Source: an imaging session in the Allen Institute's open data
# Three inputs on six micrometres of dendrite, and two streams of activity

On a short piece of dendrite 164 µm below the surface of a mouse's primary visual cortex, three synapses sat within about 6 µm of each other. For ten minutes, with no task and no recorded stimulus, each received its own pattern of glutamate. One became more active when the brain jostled in the skull, as it does when a mouse moves. Its nearest active neighbour shared some of its timing but showed no reliable preference for movement. The third ignored them both. Its best partner was a synapse in another imaging plane, at least 40 µm away and possibly on another cell.

The session yielded only four convincing synapses, so it is a case study. It suggests that one small patch of dendrite can receive separate streams of input, and that a synapse's closest partner in time need not be its neighbour.

## The system and the experiment

A neuron in the upper layers of visual cortex collects thousands of excitatory synapses. Their axons come from nearby cortical cells, from the thalamus and from other cortical areas. When a spike reaches one of these terminals, it may release a vesicle of glutamate, which briefly depolarises the dendrite. Inputs that arrive close together in space and time can reinforce each other. What a branch computes therefore depends on which of its synapses are active together.

The mouse was a five-month-old wild-type male, head-fixed on a running disc and presumably awake, about ten weeks after a cortical injection. Its labelled neurons carried two fluorescent sensors. The green one, iGluSnFR4f, reports glutamate arriving at the cell surface. After a single presynaptic spike it rises in under 2 ms and decays with a time constant of about 26 ms (Aggarwal and colleagues, Nature Methods, 2025). The red one, VADER, reports membrane voltage. Its published version is targeted to the cell body, brightens with spikes and responds only weakly to synaptic potentials (Yang and colleagues, bioRxiv, 2026).

The session was a test of these sensors. A SLAP2 two-photon microscope watched two planes at once, 124 and 164 µm deep, at roughly 100 to 200 frames per second. Each plane held a cell-body region and two strips of dendrite, for about 60 µm of dendrite in all. The depth suggests upper layer 2/3. The cell type is not recorded, and the dendrites cannot be traced to their parent cells. Each plane gave about 9.7 usable minutes.

Pupil, eye movements and running were not recorded. The only trace of behaviour is the displacement of the brain itself. Both planes saw the same jolts, aligned to within about 10 ms, so their signals can be compared on one clock.

## Single synapses: rare bursts within longer active spells

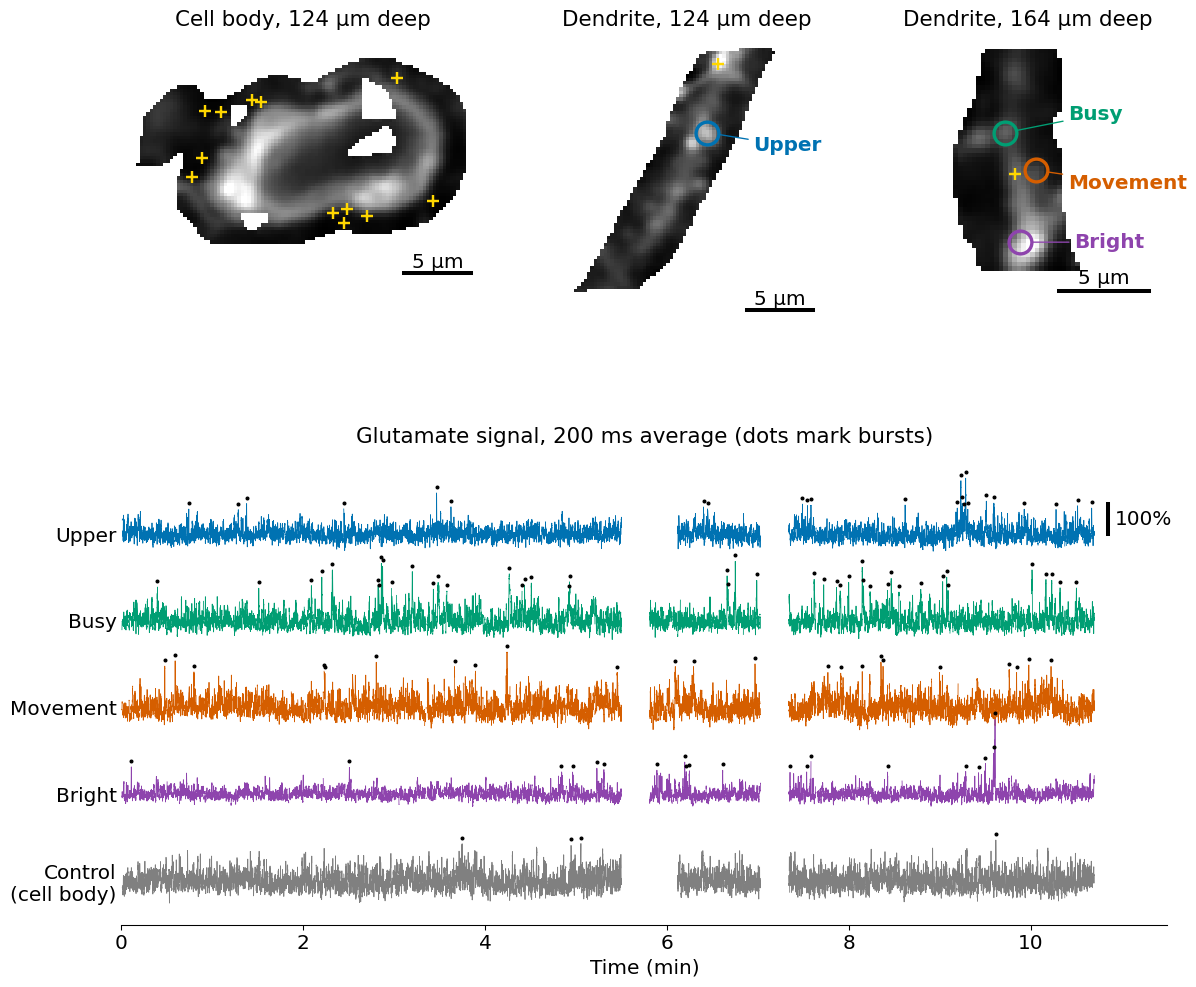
**1. Four spots on dendrites carried clear glutamate signals; spots around the cell bodies did not.** The pictures above show resting green fluorescence, with white where there is no image. Of 38 candidate release sites, 32 lay in the two cell-body regions and six on dendrites. Circles mark the four convincing sites and yellow crosses mark other candidates.

Light was scarce, and a single flash from photon noise can look like a release event. Real activity gives itself away by persisting. At four dendritic sites, the signal predicted its own value 40 to 100 ms later with correlations of 0.05 to 0.11. The cell-body sites had a median of 0.005 and a maximum of 0.023. The three deeper sites stood out in both halves of the session and the shallower one mainly in the second. Removing the effects of tissue displacement barely changed any of the four. It left the other two dendritic sites marginal, at 0.02 to 0.03.

I call the four sites synapses, although no anatomy confirms that each is a single contact. Upper lies in the shallower plane. Busy, Movement and Bright appear to share one deeper dendrite, and are named for a high burst rate, a link to movement and strong resting fluorescence. The 32 cell-body sites serve as controls for what noise and motion can produce.

The contrast fits known anatomy: cortical pyramidal cells take excitation on their dendrites and mostly inhibition on their cell bodies. It is weak evidence for that rule, because many control spots lay off the bright membrane. Nor were the remaining dendritic synapses necessarily silent. This much pyramidal dendrite would normally carry dozens, and the four are probably just the most active and best in focus.

**2. Large bursts of glutamate came two to five times a minute.** A burst here is a rise, averaged over 200 ms, that a time-scrambled copy of the same signal produces only about once in three minutes. Busy had 44 bursts, Upper 24, Movement 23 and Bright 20, giving rates of 4.5, 2.5, 2.4 and 2.0 per minute. Controls averaged 6.4 such events, with a range of 3 to 13. About a quarter of the 111 synaptic bursts may therefore be noise.

The median burst raised fluorescence by 117% and lasted about 140 ms at half height. Those values partly reflect what can be detected, since false events at the brighter controls measured 110% and about 110 ms. Long events separate the two groups better. One synaptic burst in five lasted more than 200 ms, against one in 25 at controls, and the longest lasted about 450 ms. The largest, at Bright, averaged 256% above the usual level for 200 ms. Altogether, bursts occupied under 1% of a synapse's time.

One vesicle should not hold this sensor bright for hundreds of milliseconds. The long bursts probably reflect a presynaptic neuron firing a rapid train of spikes, with repeated release. Isolated releases were mostly lost in the noise, so the true release rate must be higher than the burst rate.

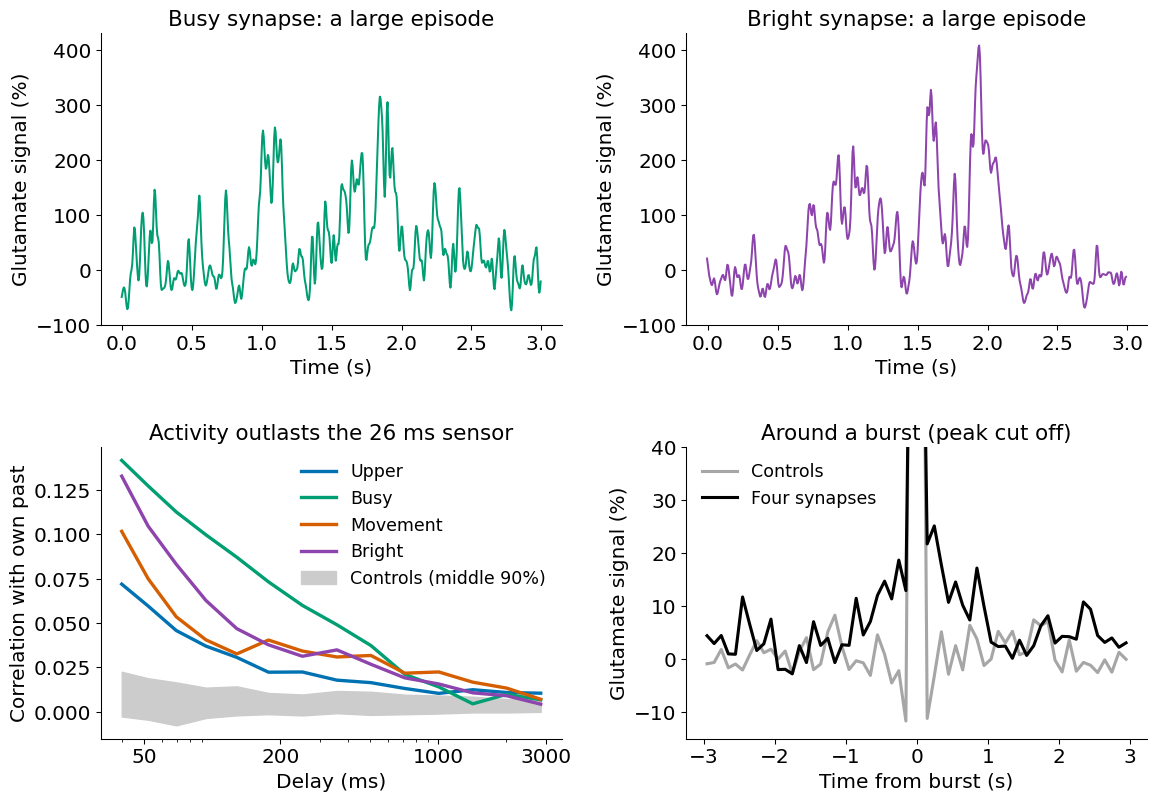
**3. A synapse that had just been active tended to stay active.** The two large episodes above each contain several surges spread over a second or more. The lower left panel shows the same persistence across the whole recording. Averaged over the four synapses, it faded in two stages, leaving a faint remainder that could not be told from slow drift. The fast stage had a time constant of about 30 ms, which matches the sensor's own decay. The slow stage took about 450 ms (95% interval 330 to 620 ms), far too long for the sensor, and the two halves of the session gave 390 and 470 ms. Both stages remained when the brain was still. The synapses also differed, with Busy dominated by a decay of about 300 ms.

Bursts rose out of an already raised background, as the lower right panel shows. From 1 to 0.25 s before a burst, the signal stood 10 ± 2% above average. Over the matching period afterwards it stood 13 ± 2% above (means and standard errors). Around control events, both values were within about 1% of zero. Bursts also bunched together. Of 107 intervals between successive bursts, 24 were shorter than 3 s, where random timing predicts 13 (p = 0.001). Most of that excess came from repeats within a second.

A burst thus left no visible period of exhaustion. Nor did it clearly boost what followed, since the rises before and after did not differ reliably. The simplest explanation is that the presynaptic neurons drifted in and out of active spells, typically lasting about half a second. Depression or facilitation at the terminal could be hidden beneath those spells, because the presynaptic spikes were not seen.

## Partners near and far

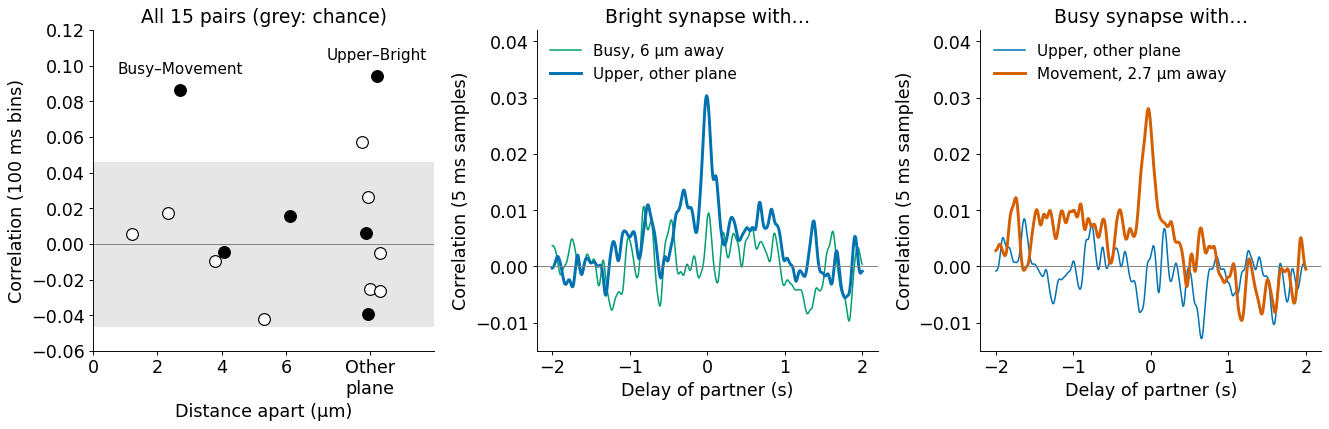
**4. The four synapses formed two loose pairs, and one pair spanned the two planes.** The left panel shows all 15 pairs of dendritic sites, with filled dots for pairs of convincing synapses. Most were no more alike than signals shifted in time against each other. In 100 ms bins, chance allows correlations up to about ±0.046, taking the number of pairs into account.

Busy and Movement, 2.7 µm apart, correlated at 0.086. Upper and Bright, separated by 40 µm in depth and an unknown distance sideways, correlated at 0.094 (both p < 0.001). Bright had no detectable relation to its own neighbours: 0.016 with Busy, 6.1 µm away, and −0.005 with Movement, 4.1 µm away. A third pair passed the threshold more narrowly, at 0.057. It too crossed planes, linking Bright to the marginal site on the upper dendrite.

Both main pairs held in each half of the session, with values from 0.07 to 0.10. Both held while the brain was still, at 0.08 for the near pair and 0.12 for the distant one. Allowing for overall changes in brightness left them almost unchanged, and no pair of controls in different planes rose above 0.04. Upper and Bright had their largest episodes within the same 40 seconds, but still correlated at 0.07 without that stretch. They are not one synapse seen twice, because most bursts at each had no counterpart at the other.

The shared activity was brief. The central peaks in the figure are about 130 ms wide for the distant pair and 200 ms for the near pair. Photon noise makes all these correlations look small, and a rough allowance for it puts both near 0.2. Even so, the largest events were mostly private. Only 10 of the 111 bursts fell within a quarter of a second of a burst at another of the four synapses, and chance predicts seven (p = 0.27).

The likely mechanism is that the axons in each pair come from neurons that join the same brief episodes of network activity. A single axon supplying both sites, with unreliable release at each, is also possible. For the near pair, spread of glutamate or light is a further rival. Against it, a marginal site on the shaft, only 1.2 and 2.3 µm from the two synapses, followed neither. That check is imperfect, since signals so close together are hard to separate. Diffusion cannot plausibly explain the distant pair.

Other work finds that neighbouring synapses in mouse visual cortex tend to be co-active during development. In adults they cluster by the part of visual space they represent, but not by preferred orientation (summarised by Kirchner and Gjorgjieva, Nature Communications, 2021). One coupled pair beside an independent neighbour fits such partial order, although four synapses cannot test it.

## One input rises with movement

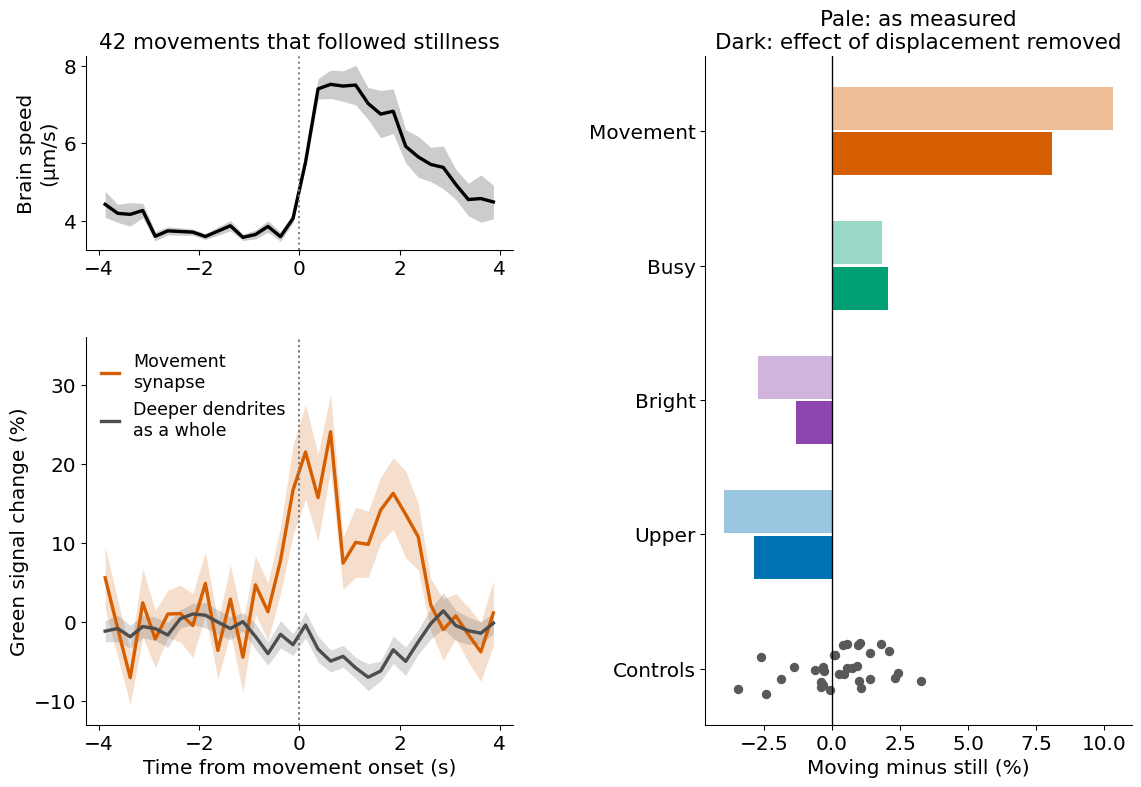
**5. One synapse received more glutamate when the brain moved.** Sideways brain motion rose above its resting jitter in 69 episodes, with a median length of 2.2 s. They filled 26% of the recording. Movements that followed stillness typically displaced the tissue by about 2 µm. They probably mark fidgets or steps.

During these episodes the Movement synapse was 10% brighter than during stillness (p = 0.001 against shifted timing). The effect was 9% in the first half of the session and 13% in the second, and it did not grow with the vigour of the movement. About half of this synapse's large bursts came during movement, twice the expected share (p = 0.02). Across 42 movements that followed at least two still seconds, the signal rose by 17 ± 4% in the first second, although only 27 of them brought a rise. It was already up by 14 ± 4% in the half second before the sideways motion began. The tissue also began to shift in depth before it moved sideways, so the early glutamate rise need not have preceded the animal's action.

Motion is a notorious source of false synaptic signals, because a small structure brightens or dims as it slides through the focus (Ryan and colleagues, Journal of Physiology, 2020). Indeed, one control brightened by 6% during movement. Several observations argue against that explanation for the synapse. After removing what displacement in three dimensions could predict, an 8% rise remained, while all 32 controls fell between −3.5% and +3.3%. The deeper dendrites as a whole dimmed by 2% during movement. In still periods, the synapse's brightness was unrelated to focal position.

The other synapses did not follow. Busy changed by +2%, within chance. Bright fell by 3% and Upper by 4%, close to the general dimming of the dendrites, and after correction both lay within the control range. Their large bursts, however, came almost only in stillness. Just one of the 44 fell during movement, where chance predicts 11 (p = 0.001). Dimming may have hidden some, and making up for it raises the count to five (p = 0.08). The distant pair may therefore favour rest, but the evidence is weaker than for the synapse that favours movement.

Spontaneous movements are known to be accompanied by widespread activity in mouse visual cortex, much more so than in monkeys (Talluri and colleagues, Nature Neuroscience, 2023). The Movement synapse may be one point where such activity reaches a dendrite. My guess is that its axon belongs to a neuron driven by arousal or motor signals. That neuron could be local, thalamic or in another cortical area. It could also be responding to a visual change caused by an eye movement.

## What the receiving cells showed

**6. The voltage sensor could not show what the bursts did to the receiving cells.** At first sight it seemed to respond. During the 87 bursts on the deeper dendrite, red fluorescence at the active synapse rose by 28 ± 3%. But at the other sites on that dendrite, all within about 6 µm, it changed by only 0.3 ± 1.7%. Voltage in a dendritic shaft should spread over that distance almost undiminished. The extra red light amounted to 6 to 8% of the extra green light and had no evident delay. It was probably glutamate-sensor light leaking into the red detector. This dendrite also seems to have held little voltage sensor: at three of its four sites, 60 to 80% of the resting red light was background. A real depolarisation, in a spine or in the shaft, could easily have gone unseen.

Across all 111 bursts, the two cell-body regions changed in red by 0.2 ± 0.2% and 0.3 ± 0.2%, no more than they did in green. That is expected if one input among thousands moves the cell body only slightly, and these dendrites may belong to other cells anyway. No spikes could be identified with confidence. Red noise at the cell bodies was 5 to 6% per sample, and the much faster voltage measurements made during the session were not among the available data. Nothing here shows that the neurons were silent.

## What this adds up to

In this one mouse, the most visible excitatory inputs delivered glutamate in rare bursts, set within active spells of about half a second. Two pairs of inputs shared a modest part of their activity over 100 to 200 ms, one pair side by side and the other far apart. One synapse tracked movement. Its partner 3 µm away showed no reliable sign of doing so, and a synapse 4 µm away leaned, if anything, towards rest.

If this is typical, a few micrometres of dendrite sample several partly independent groups of neurons, and information about the animal's state enters through particular synapses. A branch would then be well placed to detect the occasions when those groups are active together. That last step is a guess: testing it needs many more synapses, measured behaviour and a readable voltage signal from the same cell.

